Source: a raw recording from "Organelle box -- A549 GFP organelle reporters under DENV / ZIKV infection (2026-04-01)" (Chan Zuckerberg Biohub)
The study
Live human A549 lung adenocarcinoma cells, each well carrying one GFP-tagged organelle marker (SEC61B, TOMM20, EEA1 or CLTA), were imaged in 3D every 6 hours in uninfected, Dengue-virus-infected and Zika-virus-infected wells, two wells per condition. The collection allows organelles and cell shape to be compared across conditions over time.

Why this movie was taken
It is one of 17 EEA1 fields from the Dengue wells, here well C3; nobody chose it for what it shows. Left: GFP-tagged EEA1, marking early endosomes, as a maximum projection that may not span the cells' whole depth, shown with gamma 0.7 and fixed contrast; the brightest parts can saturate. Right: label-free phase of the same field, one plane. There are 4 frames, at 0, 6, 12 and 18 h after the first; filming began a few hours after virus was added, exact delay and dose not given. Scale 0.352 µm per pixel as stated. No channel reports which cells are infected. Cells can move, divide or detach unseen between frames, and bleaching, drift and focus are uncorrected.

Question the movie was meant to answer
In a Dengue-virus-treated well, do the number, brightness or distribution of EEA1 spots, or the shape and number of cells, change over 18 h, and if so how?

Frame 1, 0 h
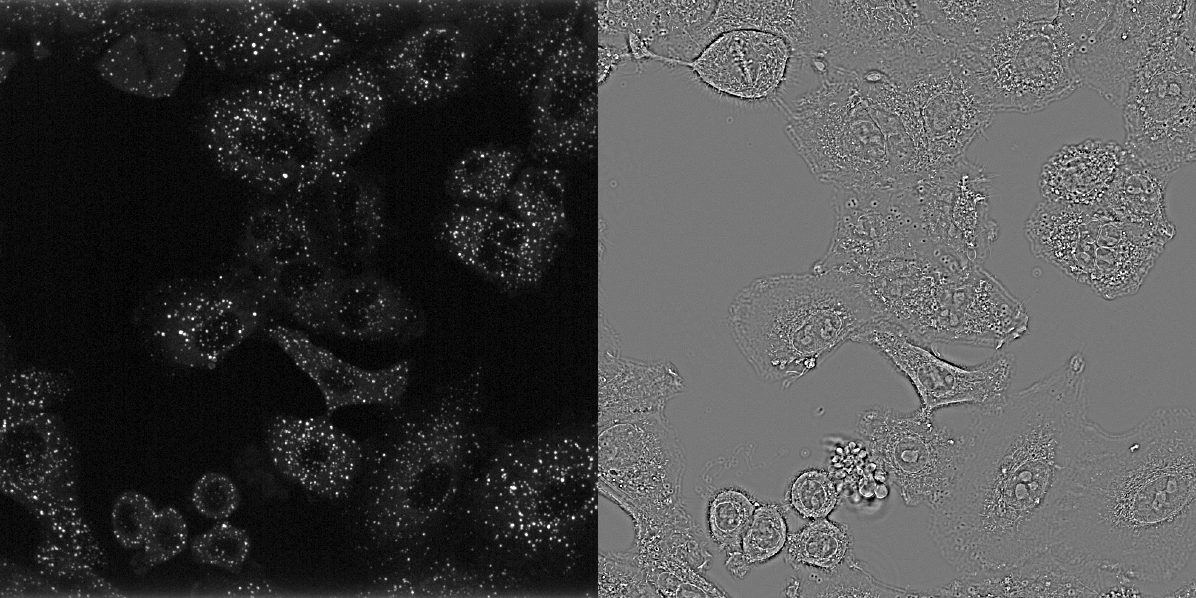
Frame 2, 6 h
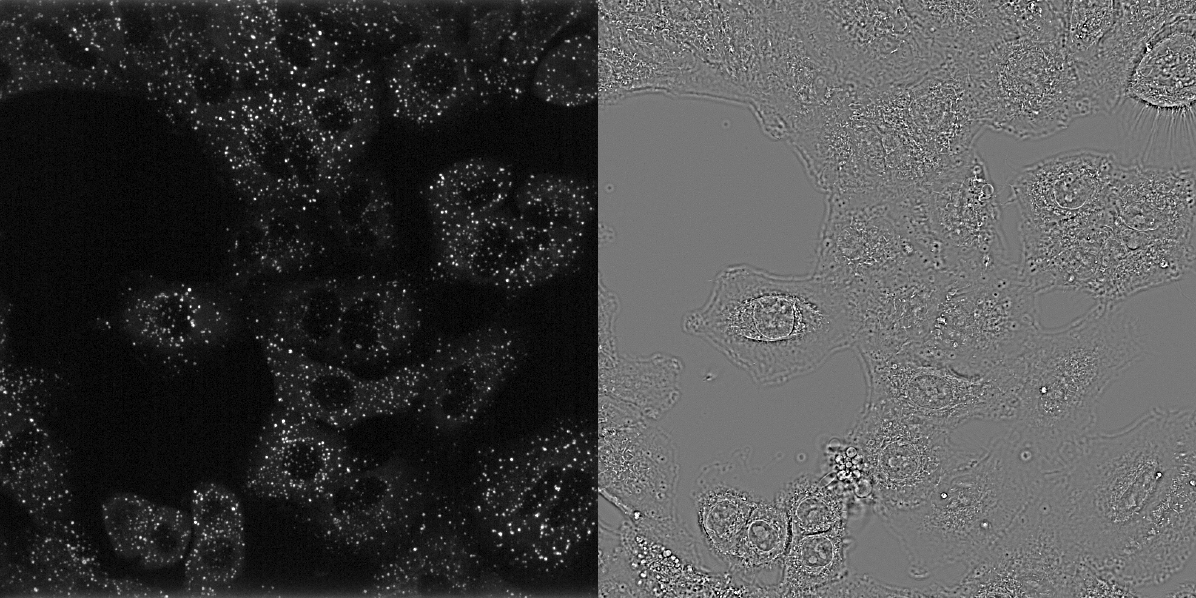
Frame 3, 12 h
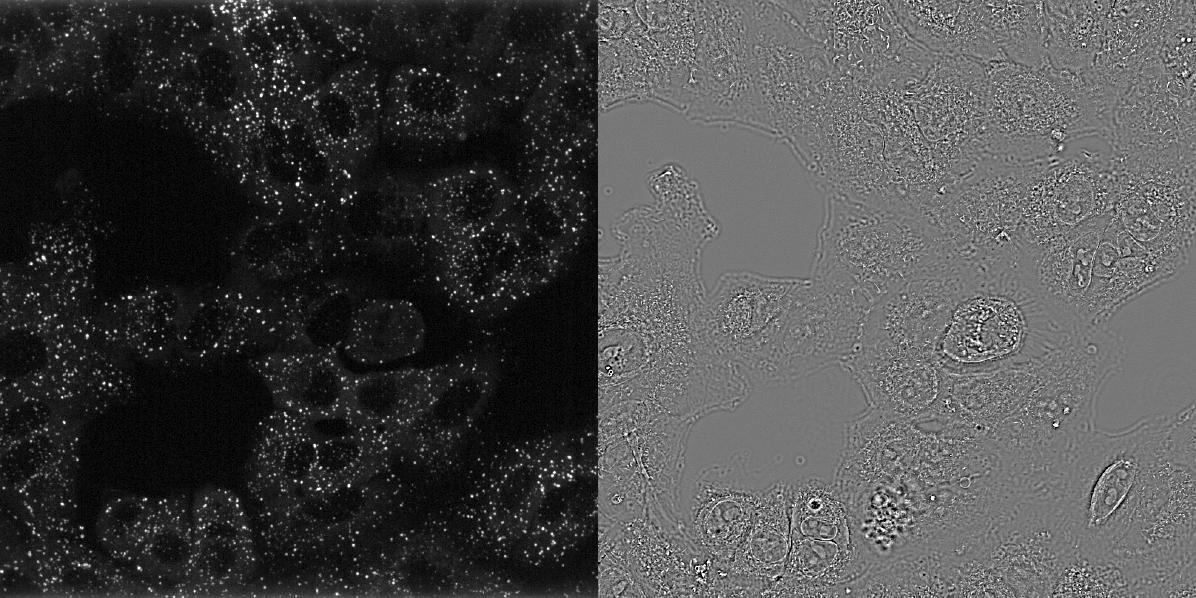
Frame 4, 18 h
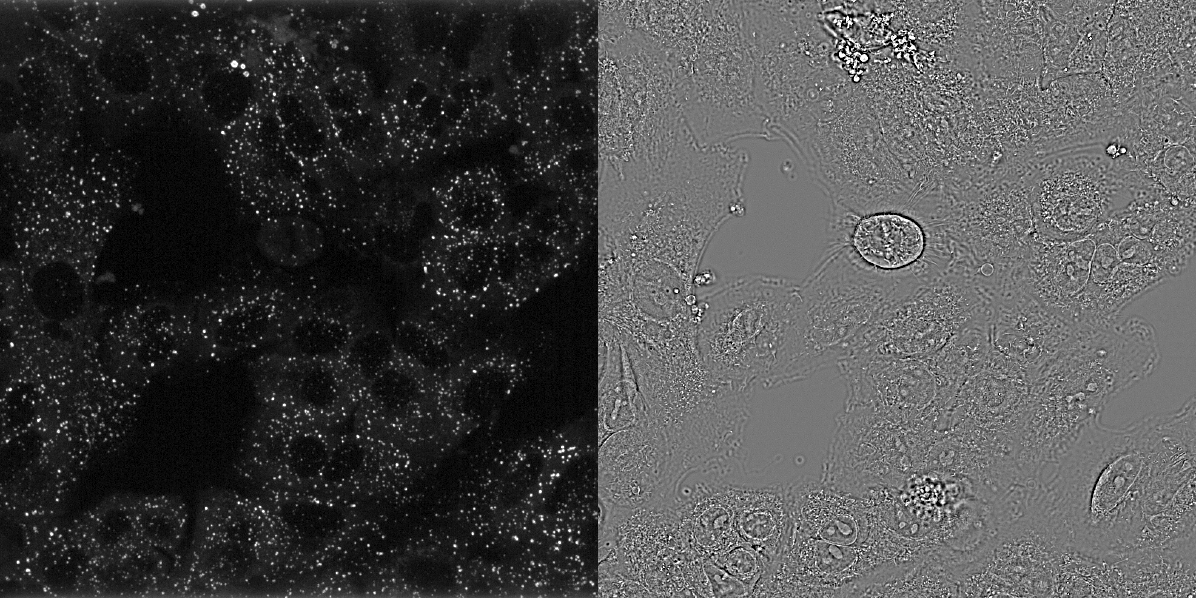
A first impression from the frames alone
Early endosomes appear dense and bright in cells just before a blebbed, probably dying cluster appears there. At 12 h the cells at the top edge carry the most crowded bright EEA1 spots in the field, and phase shows no refractile debris there. At 18 h a blebbed, refractile cluster lies at nearly the same place, most of the bright spots are gone, and diffuse haze plus a few large round bright bodies remain nearby. Endosome accumulation or fusion may precede death, through stalled maturation, stress, or high EEA1-GFP expression. The haze fits release of EEA1 from membranes as PI3P or membrane integrity is lost. Alternatives are a cell thickening and piling up before detachment, or debris drifting in. The field edge cuts the cells and 6 h separates the frames, so identity is not proven. Infection is unmarked, so this is not evidence of dengue killing.

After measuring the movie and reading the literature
Bright endosome patch before a dying-cell cluster
In one dengue-treated field, the densest patch of bright early endosomes stood at the image edge six hours before blebbed cell remains appeared beside it, but the two cannot be shown to be the same cell, and no such patch came before two other blebbed clusters in the same well.

The tests this claim needs mostly cannot be run: cell identity across a 6 h gap, spot density per volume, a death dye and an infection stain. The one comparison available, other corpses, came out against a general rule: 0 of 2.

What is seen is one event. At 12 h cytoplasm at the top edge carries the densest bright EEA1 spots of the field. Its summed signal (8053) is about 10% above the highest window in five other movies (7351), and the window was chosen after seeing it. Against the median in-cell window it reads 1.52, 1.86, 4.18 and 0.51 at 0, 6, 12 and 18 h. The raised background at the image edge does not brighten spots. Phase shows no debris at 12 h and a large blebbed cluster at 18 h.

The link is untested. The blebs are centred about 14 µm from the patch, and in their fixed footprint EEA1 was flat over the first three frames (1.67, 1.80, 1.75). A neighbouring nucleus moved toward the bleb site, covering about half of the offset, so identity is possible but not shown.

In a second field of the same well two blebbed corpses followed apparent precursors, identified by eye. Their sites read 0.88 and 0.86 one frame earlier. That fixed-footprint measure would also miss the main event, so I rely more on the whole-frame search: no window in those preceding frames exceeded 5976 and 4851. A third cell there read 1.42 before blebbing, but kept its spots and is not clearly dead. The other four opened movies had no clear new corpse, so nothing can be said about uninfected wells or dengue.

Haze covers the blebs (68 against 49) and also the two other corpses, and old debris shows some by 18 h; its origin is open. The bright round bodies are hollow rings beside the blebs and similar ones occur in a Zika field without a corpse nearby.

The maximum projection could have made or enlarged the patch by stacking spots of a thicker or contracted cell. Unraised diffuse signal argues against thickness alone but cannot replace the stack. The single phase plane could miss a cell out of focus, and saturation limits the brightest spots.

My best account is an EEA1-bright cell crowded or contracted at the edge, after which it or a neighbour died (52%). A departing bright cell with an unrelated death (25%), true accumulation (20%) and artefact (3%) remain. The nearest opened papers report EEA1 cleavage in dying cells and endosome enlargement by EEA1 overexpression. Only the order of accumulation before death would be new, and one event does not establish it.

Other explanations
1. True EEA1 accumulation or clustering in the cell about to die: about 20%. For: rise from 1.86 to 4.18 in 6 h, brighter and slightly wider spots, diffuse signal not raised, signal gone at 18 h. Against: absent before 2 of 2 other clusters; flat in the bleb footprint; cell cut by the edge; one event.
2. Unrelated: the bright cell left the field and another cell died or debris settled: about 25%. For: 14 µm offset, flat bleb footprint, cells move between frames, and a debris clump at the bottom of this field exists from 0 h (movie sheet). Against: neighbouring nucleus moved toward the bleb site; the cluster has GFP haze where old debris was dim at 0 h (23 against 19). But that debris read 38 against 26 at 18 h, so haze does not prove a fresh corpse.
3. Edge, bleaching or display artefact alone: about 3%. Spot amplitude is not inflated at the edge.
Ring bodies: enlarged endosomes, macropinosomes or debris taken up by a neighbour; similar rings occur without a corpse nearby. Haze: cytosolic reporter, reporter freed from membranes, autofluorescence or out-of-focus light; not separated.

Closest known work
Nearest opened: PMC6453936 (passages): caspase-1 cleaves and releases EEA1 in macrophages; it cites EEA1 cleavage at Asp127/Asp132 in apoptosis. Same: EEA1 changes in dying cells. Differs: biochemistry, no accumulation before death in the passages read, no dengue.
PMC3673817 (passages opened): wild-type EEA1 overexpression in COS7 clusters and enlarges endosomes. Same: brighter, larger EEA1 endosomes without death. Differs: transfection, no death time course.
Abstracts only: PMC9319841, PARP1 and Rab5 inactivation after DNA damage; PMC8946653, PI3P loss dissociates FYVE modules; PMC10837083, epithelial cells engulf damaged neighbours; PMC3966871, proteomics of dengue-2 A549.
Left as possibly new: only the order, accumulation first and then death, which is unproven here.

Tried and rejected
Top-edge intensity artefact for spots: rejected. Stage drift between 12 and 18 h: rejected. General pre-death brightening: not seen before 2 of 2 other clusters. Those two were measured in fixed bleb footprints (0.88 and 0.86), and this same measure misses the rise in the main movie (1.75, flat), so by itself it is a weak negative; window sizes also differ. The stronger negative is that no window anywhere in the preceding DENV1_7 frames approached 8053 (5976 and 4851), a search that does find the main patch. A third blebbing cell there read 1.42 before and 1.35 during blebbing and kept its spots; a similar cell blebbing at 0 h seems to have spread by 6 h, so blebbing alone is not death. One corpse site read 1.59 at 0 h, 12 h before the frame preceding its blebs. Ring bodies as a death marker: rejected.
Not run: z-stack and per-volume density (not supplied), cell identity across 6 h, death dye, infection stain, death events in uninfected wells, the four listed movies not opened.

